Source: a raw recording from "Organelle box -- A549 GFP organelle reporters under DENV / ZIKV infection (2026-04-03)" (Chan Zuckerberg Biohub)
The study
Live human A549 lung adenocarcinoma cells, each well carrying one GFP-tagged organelle marker, are imaged in 3D every 6 h on a spinning-disk confocal, in two uninfected wells, a dengue-infected well and a Zika-infected well.

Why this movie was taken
It is one of many fields collected as a survey, not chosen for an event. It shows Zika well D5 (9 fields with this marker; 9 dengue and 14 uninfected fields for comparison). Left panel: GFP-tagged GOLGA2, a Golgi marker, as a maximum projection that may not span the cells' whole depth; gamma 0.7, fixed contrast, brightest parts can saturate. Right panel: label-free phase of the same field, one plane. 0.352 µm per pixel. Four frames, at 0, 6, 12 and 18 h after the first; filming began a few hours after virus was added, exact delay and dose not given. No channel reports which cells are infected. Cells can move, divide or detach unseen between frames. No correction for bleaching, drift or focus was added. Fields of one well may overlap and are not independent replicates.

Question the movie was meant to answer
In a well given Zika virus, do the distribution and brightness of the Golgi marker, and the cells' shape and number, change or stay the same over 18 h?

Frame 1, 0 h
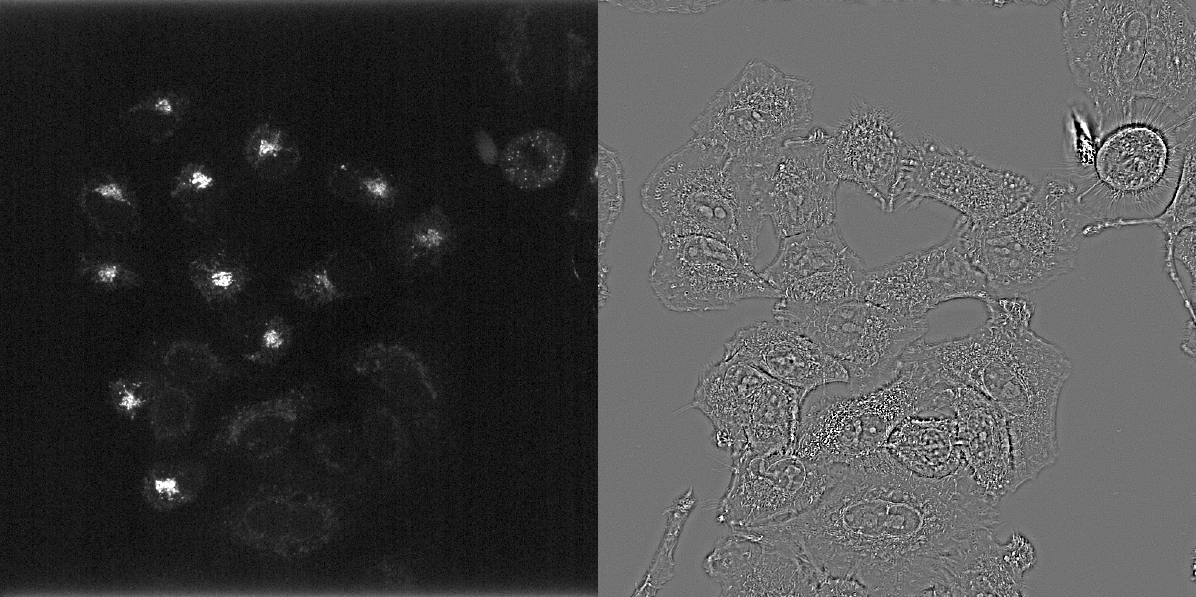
These A549 cells, a lung epithelial line, carry GFP on GOLGA2 (GM130), a matrix protein on the cis face of the Golgi. GOLGA2 helps tether vesicles arriving from the ER and link stacks into a ribbon, which microtubules and dynein normally hold beside the nucleus, near the centrosome. Zika virus is known to replicate on ER membranes, and its new particles mature through the Golgi, where furin cleaves prM. The experiment asks whether Golgi organisation and the cells themselves change under that load, though nothing here identifies which cells are infected.

At this early point most of the island looks healthy: the cells are flat, spread and in contact around a few gaps. About a dozen keep a compact, bright juxtanuclear Golgi, some resolved into short ribbon-like pieces. Several neighbours lower in the island, including a very large cell, show only a faint perinuclear arc or ring. They may express little tagged protein or have a looser Golgi; one frame cannot tie this to virus. A rounded cell outside the island, held by radial retraction fibres, has GOLGA2 scattered in puncta. This fits mitosis, when the Golgi normally disperses, but early death or infection-related rounding remains possible.

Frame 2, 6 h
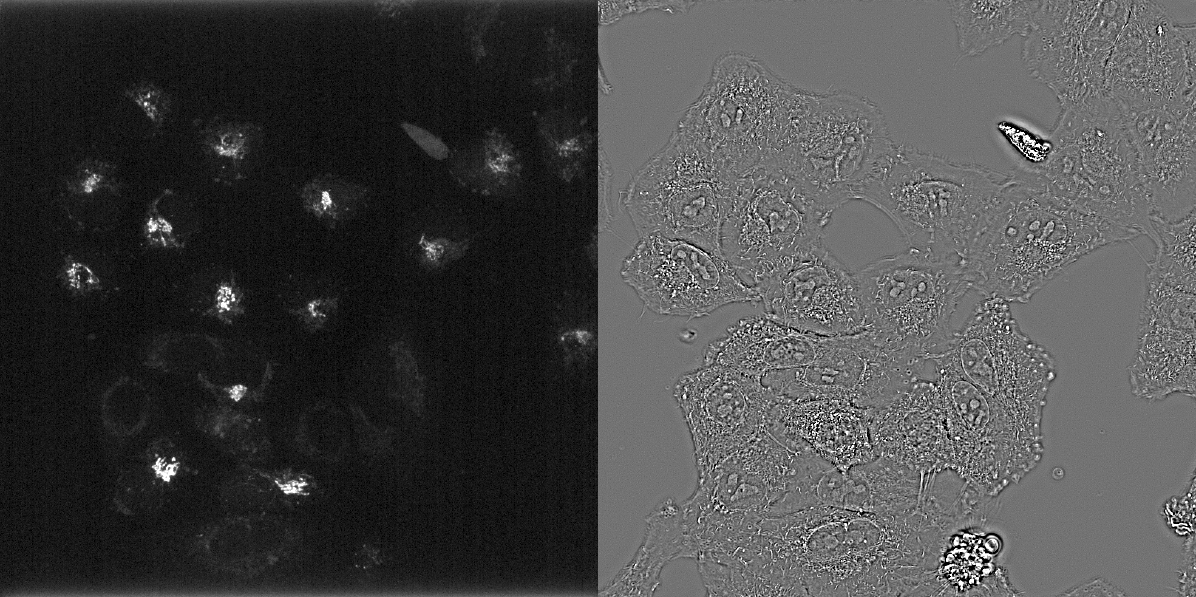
The Golgi is loosening across much of the island while staying beside the nucleus, so the microtubule-dynein pull toward the cell centre seems intact. Denser GOLGA2 clusters have given way to separate short elements, arcs or a ring, and the typical spread of one Golgi about its own centre has risen from about 2.6 to 3.1 µm. Uninfected fields did not loosen over the same 6 h. Ribbon unlinking occurs during migration and before mitosis (PMC6713163), so these remain possible causes, as does early viral stress; no signal shows which cells are infected.

The rounded cell outside the island has probably left mitosis. A flat cell now occupies its place with GOLGA2 gathered again, which supports mitosis over early death, since Golgi fragments normally reassemble afterwards. This cell seems to hold two nuclei beside one Golgi, so whether it split into two cells or stayed binucleate is uncertain; the next labelled cell could be a sister or a neighbour that moved in.

The weak perinuclear rings persist lower down, making a brief mitotic state unlikely there and low expression plausible. Most cells remain spread and have moved, narrowing the upper gap. At the island's lower edge, a granular, blebbed body with faint GOLGA2 is probably a dying cell; its cause is unknown.

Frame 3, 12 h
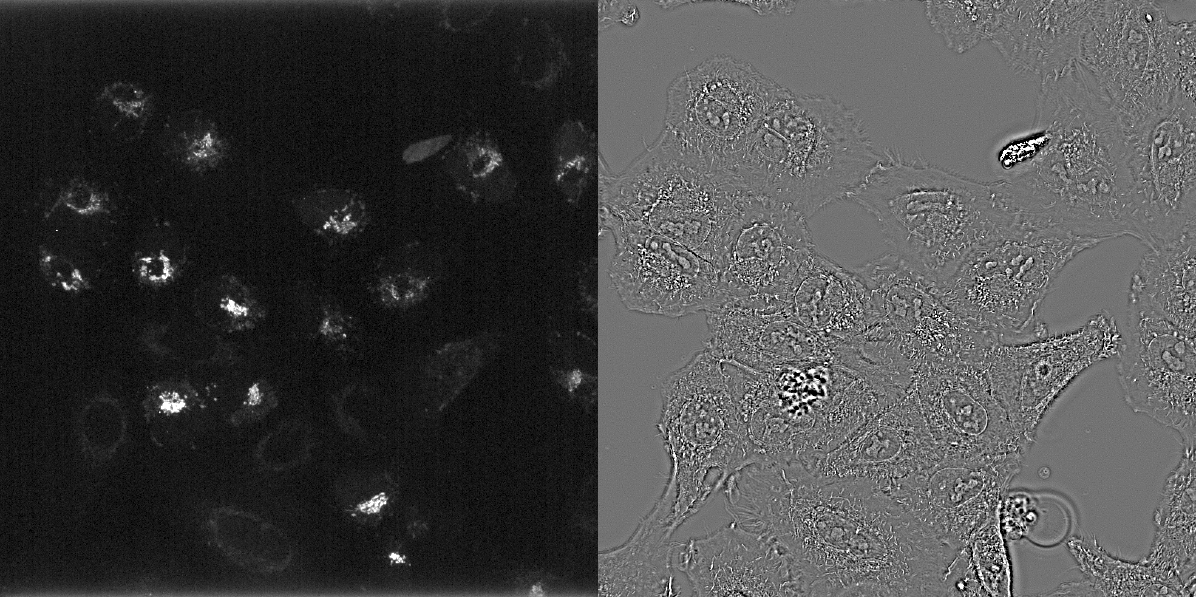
The Golgi is opening around a juxtanuclear hollow in several cells, without dispersing. GOLGA2 forms a hollow ring about 5 µm across inside in one left-hand cell, looser rings in its far-left neighbour, in a cell below and right of the upper gap, and in the cell where the rounded one stood, and an open arc in a cell beside the gap that was compact at 6 h. These rings lie beside or partly over the nucleus and enclose granular cytoplasm, so they are not simply Golgi wrapped round a nucleus. Typical Golgi spread has risen to about 3.7 µm, while in uninfected fields at this time most Golgi are compact, near 2.4 µm.

In astrocytoma cells, Zika condenses the ER into a toroidal compartment beside the nucleus, already present in some infected cells by 12 h after infection, with centrosome and Golgi closely associated (PMC8699624). Such a compartment could be hollowing these Golgi, but nothing here labels it, and migration or the cell cycle could contribute.

Cell damage is clearer. A granular cell with hazy GOLGA2 at 6 h has probably condensed into the dark, clumped body mid-island, with stray puncta close by. The blebbed body at the lower edge persists, now with a large clear bleb, beside a narrow cell with a tightly condensed Golgi. At the island's right margin, a weakly labelled cell has become elongated. Most cells remain spread, and the faint rings persist.

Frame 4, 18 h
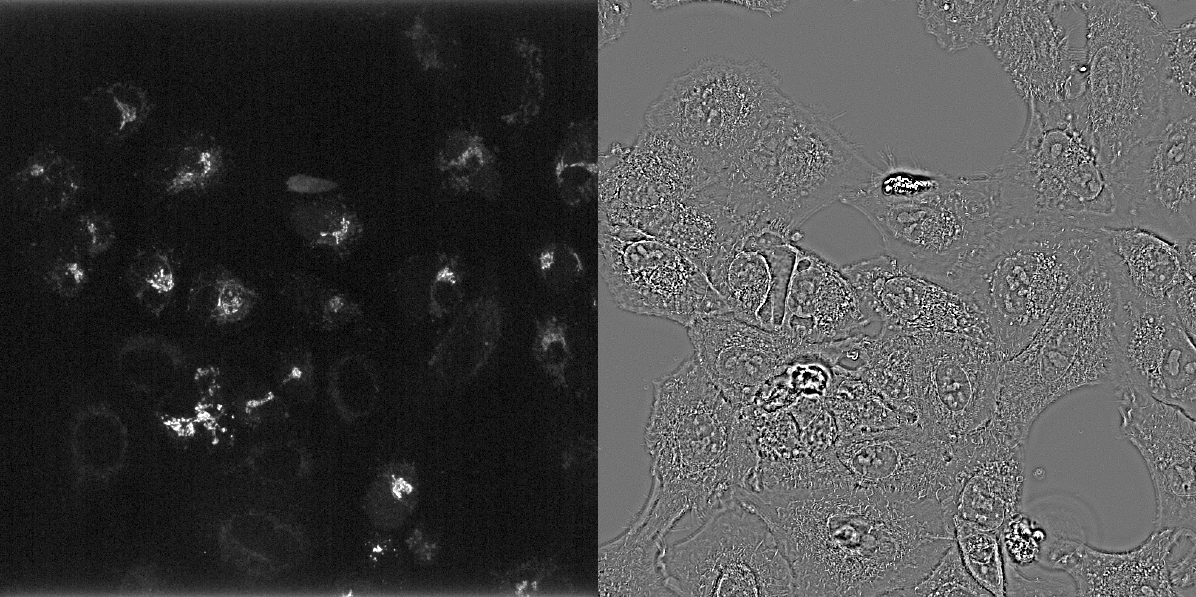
The Golgi is still remodelling cell by cell, and some of the looseness seems to reverse. The left-hand cell whose GOLGA2 formed a ring at 12 h has a dense cluster again, and the dim, scattered Golgi on the right has probably regathered. A compact neighbour has meanwhile opened into a network, a cell near the top of the island has a Golgi stretched into an arc, and GOLGA2 at the island's left edge lies in separate small pieces. Regathering in two cells argues against a purely one-way hollowing by a growing Zika compartment, but does not exclude one in the others. Uninfected Golgi remain mostly compact at this time, so ordinary growth and migration alone seem a weak explanation.

The largest change is mid-island, where bright GOLGA2 extends as branched clumps and puncta among small, crowded, granular cells beside and beneath the condensed body. Local fragmentation from stress or dying cells, overlapping cells or recent division could explain it. Just to the right, one Golgi has given way to two, with tapered ends facing each other, perhaps in new daughters. The cell where the rounded one stood now clearly has two nuclei flanking a single Golgi, suggesting that its division did not separate the daughters.

The lower dying cell has lost most of its clear bleb. The elongated right-margin cell appears to have spread again, suggesting migration rather than damage. Most cells remain attached, and the faint rings persist, so there is no field-wide Golgi dispersal or cell loss by 18 h.

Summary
GOLGA2, a cis-Golgi matrix protein, helps tether incoming vesicles and link stacks into a ribbon, which microtubules and dynein normally hold beside the nucleus. At 0 h about a dozen island cells had a compact, bright juxtanuclear Golgi, while lower neighbours showed only faint perinuclear arcs or rings. A rounded cell outside the island carried scattered GOLGA2 puncta. By 6 h a flat cell with a gathered Golgi occupied its place, so it had probably passed through mitosis; at 18 h that cell has two nuclei and one Golgi, so its daughters may not have separated.

From 6 to 12 h many Golgi opened into pieces, arcs or rings around a juxtanuclear hollow. By 18 h some had regathered while others opened, so remodelling was cell by cell and partly reversible. Mid-island, a condensed body appeared at 12 h, and by 18 h bright, branched GOLGA2 fragments lay among crowded, granular cells beside it. A second, blebbed body, probably a dying cell, persisted at the lower edge from 6 h. Most cells stayed spread and attached while they migrated.

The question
The movie answers partly. Golgi distribution changes: the typical spread of one Golgi about its centre is about 2.6, 3.1, 3.7 and 2.7 µm at 0, 6, 12 and 18 h, leaving out the fragmented mid-island group. Three uninfected fields stay near 2.1 to 2.4 µm when pooled, with mostly compact Golgi, so the loosening exceeds what they show, most clearly at 6 and 12 h. GOLGA2 shows no clear field-wide loss of brightness, but saturation and uncorrected bleaching or focus prevent a firm reading. Cells change shape as they migrate, and two probable deaths and one probable mitosis occur, without obvious net loss; entry, exit and overlap make exact counts unreliable. Two other fields of this Zika well hold about four to seven large, condensed, granular bodies each at 18 h, against none or one in each uninfected field, so this field is among the less damaged. A Zika effect is plausible but unproven: infected cells are unidentified, the Zika fields share one well, and the comparison covers few fields.

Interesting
1. The mid-island cells at 18 h have branched, punctate GOLGA2 beside a condensed body. This could be Golgi fragmentation in stressed or infected cells, or the overlapping Golgi of crowded daughters. The pattern is clear; its cause is uncertain. Imaging every 10 minutes, then staining for Zika envelope protein and cleaved caspase-3, would separate these.

2. Several Golgi at 12 h ring a hollow beside the nucleus. In astrocytoma cells, Zika builds a toroidal ER compartment there, with the Golgi on its surface or in its core (PMC8699624, PMC13517270). The rings are clear; the link is a guess, and one ring became dense again by 18 h. Staining for double-stranded RNA, Zika NS3 and the centrosome would test it.

3. Faint perinuclear rings without a bright Golgi appear in lower cells at every time point. Similar cells occur in uninfected fields, so infection is not needed to explain them. They could reflect low tagging, mislocalised protein or autofluorescence. Antibody staining for GM130 and a second Golgi protein, alongside untagged cells, would decide.

